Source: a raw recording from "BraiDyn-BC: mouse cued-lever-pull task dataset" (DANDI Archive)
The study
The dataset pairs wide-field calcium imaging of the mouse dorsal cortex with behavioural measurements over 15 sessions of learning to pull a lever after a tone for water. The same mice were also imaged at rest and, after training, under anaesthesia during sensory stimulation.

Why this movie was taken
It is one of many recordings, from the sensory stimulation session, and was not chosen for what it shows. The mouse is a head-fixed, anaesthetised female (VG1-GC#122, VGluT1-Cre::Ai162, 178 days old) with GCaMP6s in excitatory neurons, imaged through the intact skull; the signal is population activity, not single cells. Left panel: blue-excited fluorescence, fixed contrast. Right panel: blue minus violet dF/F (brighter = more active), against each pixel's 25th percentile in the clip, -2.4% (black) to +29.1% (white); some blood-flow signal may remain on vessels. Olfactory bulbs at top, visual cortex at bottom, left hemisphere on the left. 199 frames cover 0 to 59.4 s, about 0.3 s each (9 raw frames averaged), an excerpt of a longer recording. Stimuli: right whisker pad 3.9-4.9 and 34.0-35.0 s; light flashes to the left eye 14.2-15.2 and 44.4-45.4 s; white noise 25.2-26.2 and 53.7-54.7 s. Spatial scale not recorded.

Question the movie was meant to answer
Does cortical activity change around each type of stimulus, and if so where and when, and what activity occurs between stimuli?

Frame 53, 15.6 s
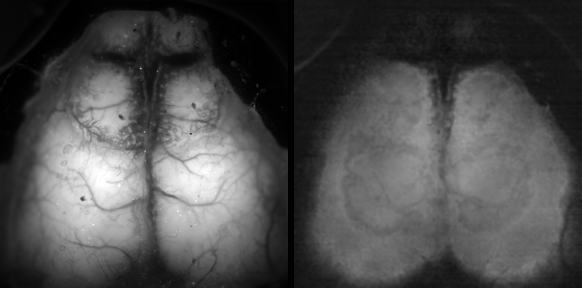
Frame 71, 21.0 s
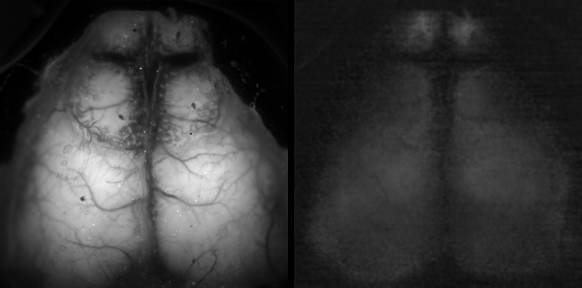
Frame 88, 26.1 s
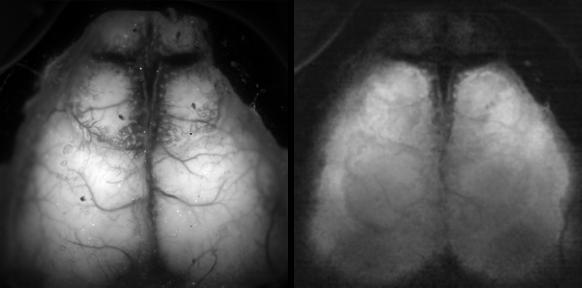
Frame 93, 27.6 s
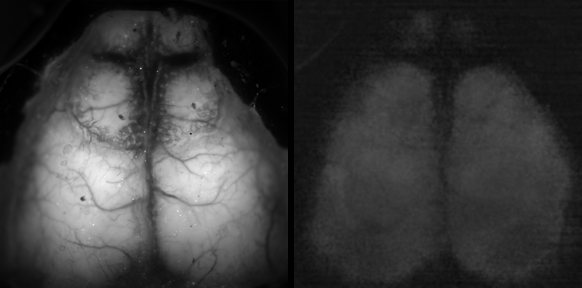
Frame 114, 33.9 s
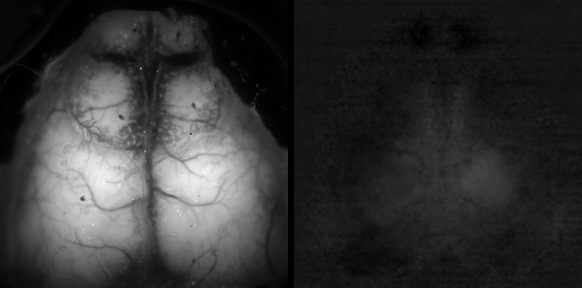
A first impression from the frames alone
The same flash starts a cortex-wide back-to-front wave from silence but stays local as a wave ends. Seen: after about 2-3 s of silence, the 14.2 s flash is followed by a right posterior rise and a wave running forward to frontal cortex. The 44.4 s flash meets a falling wave, and activity stays in visual cortex until a separate medial parietal and retrosplenial wave begins at 48.3 s. Inference: visual cortex itself can respond in the post-wave period while long-range spread fails, so the block may lie in recurrent or inter-areal recruitment rather than in thalamic input. This would be a regional gate rather than a uniform refractory state. One trial of each kind cannot exclude a coincident spontaneous wave at the first flash.

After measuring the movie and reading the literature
Recent cortical wave may keep flash response local
In one anaesthetised mouse, one flash in a quiet period was followed by a wave over the dorsal cortex starting in visual cortex, while one flash as a wave was ending excited almost only visual cortex; published work in other mice reports this kind of refractory effect, but two such flashes in a second mouse here did not show it clearly.

The key test, sorting many flashes by time since the last wave, cannot be run on these excerpts: there is one flash of each kind in the main movie, and three in two other mice do not repeat the contrast. What follows is a confirmed description of two trials, plus an explanation taken largely from print.

Under this anaesthetic the cortex alternates between broad waves and near silence, so the fate of a sensory input may depend on when it arrives. The first flash came about five seconds after the last wave peak. Right visual cortex, opposite the stimulated eye, rose first, then retrosplenial and left visual cortex, then limb and barrel cortex, and frontal cortex about 0.4 s later. This is 1 of 13 rises in the clip with a clear right-visual lead, and such a right-sided step occurs in 4.1% of windows. A coincident wave remains possible: by rate alone it has a 10% chance, and another mouse shows right-leading posterior waves not triggered by a flash.

The second flash came 0.6 s after a wave peak. With the decay subtracted, visual cortex gained up to about 13%, retrosplenial at most about 3%, and limb, barrel and frontal areas 1% or less. The next wave began at 48.3 s in parietal and retrosplenial cortex. Early right visual rises were similar, which suggests comparable drive, but thalamic input was not measured.

Evidence against: in rec_16131051, two flashes near a wave's end gave no clear local response and were followed by spreading rises; in rec_16130892 a visual-only rise came late and with an unremarkable early step; so falling-wave flashes stayed clearly local in 1 of 3. Visual-only rises by a loose test also occur without flashes. White noise in a quiet period evoked no prompt wave.

Processing is unlikely to have made the pattern: blue-only fluorescence agrees. Averaging to 0.3 s makes the onset order interpolated, the in-clip baseline and black clipping could shift onsets slightly, and the 59 s excerpt is what limits the count.

The explanation is known. PMC9722264 shows flashes outside a roughly 2 s window evoking waves from V1 across cortex, while flashes within it leave the fast V1 response and nothing in somatosensory cortex. PMC5658067 reports refractory, all-or-none evoked waves in rats. The source paper passages found give only averaged maps. What is left as new is a bilateral picture of one trial, so I score it low.

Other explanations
1. Coincident spontaneous wave at flash 1. FOR: about 10 other waves in 59.7 s give roughly a 10% chance of an onset within 0.6 s; waves began just before or at both whisker stimuli and one noise burst; rec_16131051 has right-leading (0.12-0.19 s) or posterior-first waves not triggered by a flash. AGAINST: no other of 13 rises in this movie starts in right V1; such a right-minus-left step occurs in 4.1% of windows. A mixture (local flash response plus a coincident wave) is not excluded. About 0.13.

2. Spread at flash 2 masked by the decaying indicator. AGAINST: decay-subtracted hindlimb and frontal signals stay within 0.8%, barrel within 1%, when flash 1 reached 15-24%; V1 added on top of the decay. Subtraction assumes decays repeat across waves. About 0.04.

3. Flash 2 local activity is a spontaneous visual-only event. FOR: the loose test flags four other visual-only rises without flashes. AGAINST: right-first step in 2.1% of windows, lasting over 3 s in compact patches. About 0.04.

4. Weaker second flash or adaptation over 30 s. AGAINST: early V1 excess was not smaller. About 0.02.

5. Blood-flow or light-leak artefact. AGAINST: same in blue-only fluorescence, right-first, anatomically confined; red LED with a 536/40 emission filter. About 0.02.

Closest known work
PMC9722264 (J Neurophysiol 2022; opened, results and discussion read): the same phenomenon. Visually evoked slow waves start in V1 and travel anterolaterally; within about 2 s after a spontaneous wave onset the V1 fast response persists but nothing reaches S1. Differs: mainly isoflurane, 10 ms flashes, wide-field imaging of most of one hemisphere, and the refractory comparison rests on LFP at two sites. Left as new here: only a bilateral wide-field picture of one such trial, under another anaesthetic.
PMC5658067 (eLife 2017; opened by keyword): all-or-none sensory-evoked calcium waves in isoflurane rats with refractory behaviour; forepaw stimulation and fibre recording, so spatial confinement is not shown.
Stroh et al. 2013 Neuron (cited in both for refractoriness and visually evoked waves; not opened).
Kuroki et al. 2018 Cell Reports (cited by the source for the same anaesthetic mix; searched for, a check, not found or opened).
PMC3733618 (urethane state-dependent waves, rat visual cortex; abstract opening only).

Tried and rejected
Looked for another right-V1-first onset in this movie: none among 13 rises; the same test finds right-leading waves in rec_16131051, so the measure can detect them and the pattern is not unique to flashes across mice. Looked for hidden spread after flash 2 with four template decays: only visual cortex and a small retrosplenial excess remained. Window null for a right-minus-left step: unusual after both main flashes (4.1%, 2.1%), not after the three in other mice (40%, 11%, 33%). Visual-only-rise test: it does not isolate the flash; four other flagged times in the main movie have no flash, and 9 and 7 times are flagged in the others. Silence as sufficient for any stimulus: white noise at 53.7 s, about 2 s after activity fell below 5%, evoked no wave until about 56.6 s. Awake movies were not opened because they have no flashes.

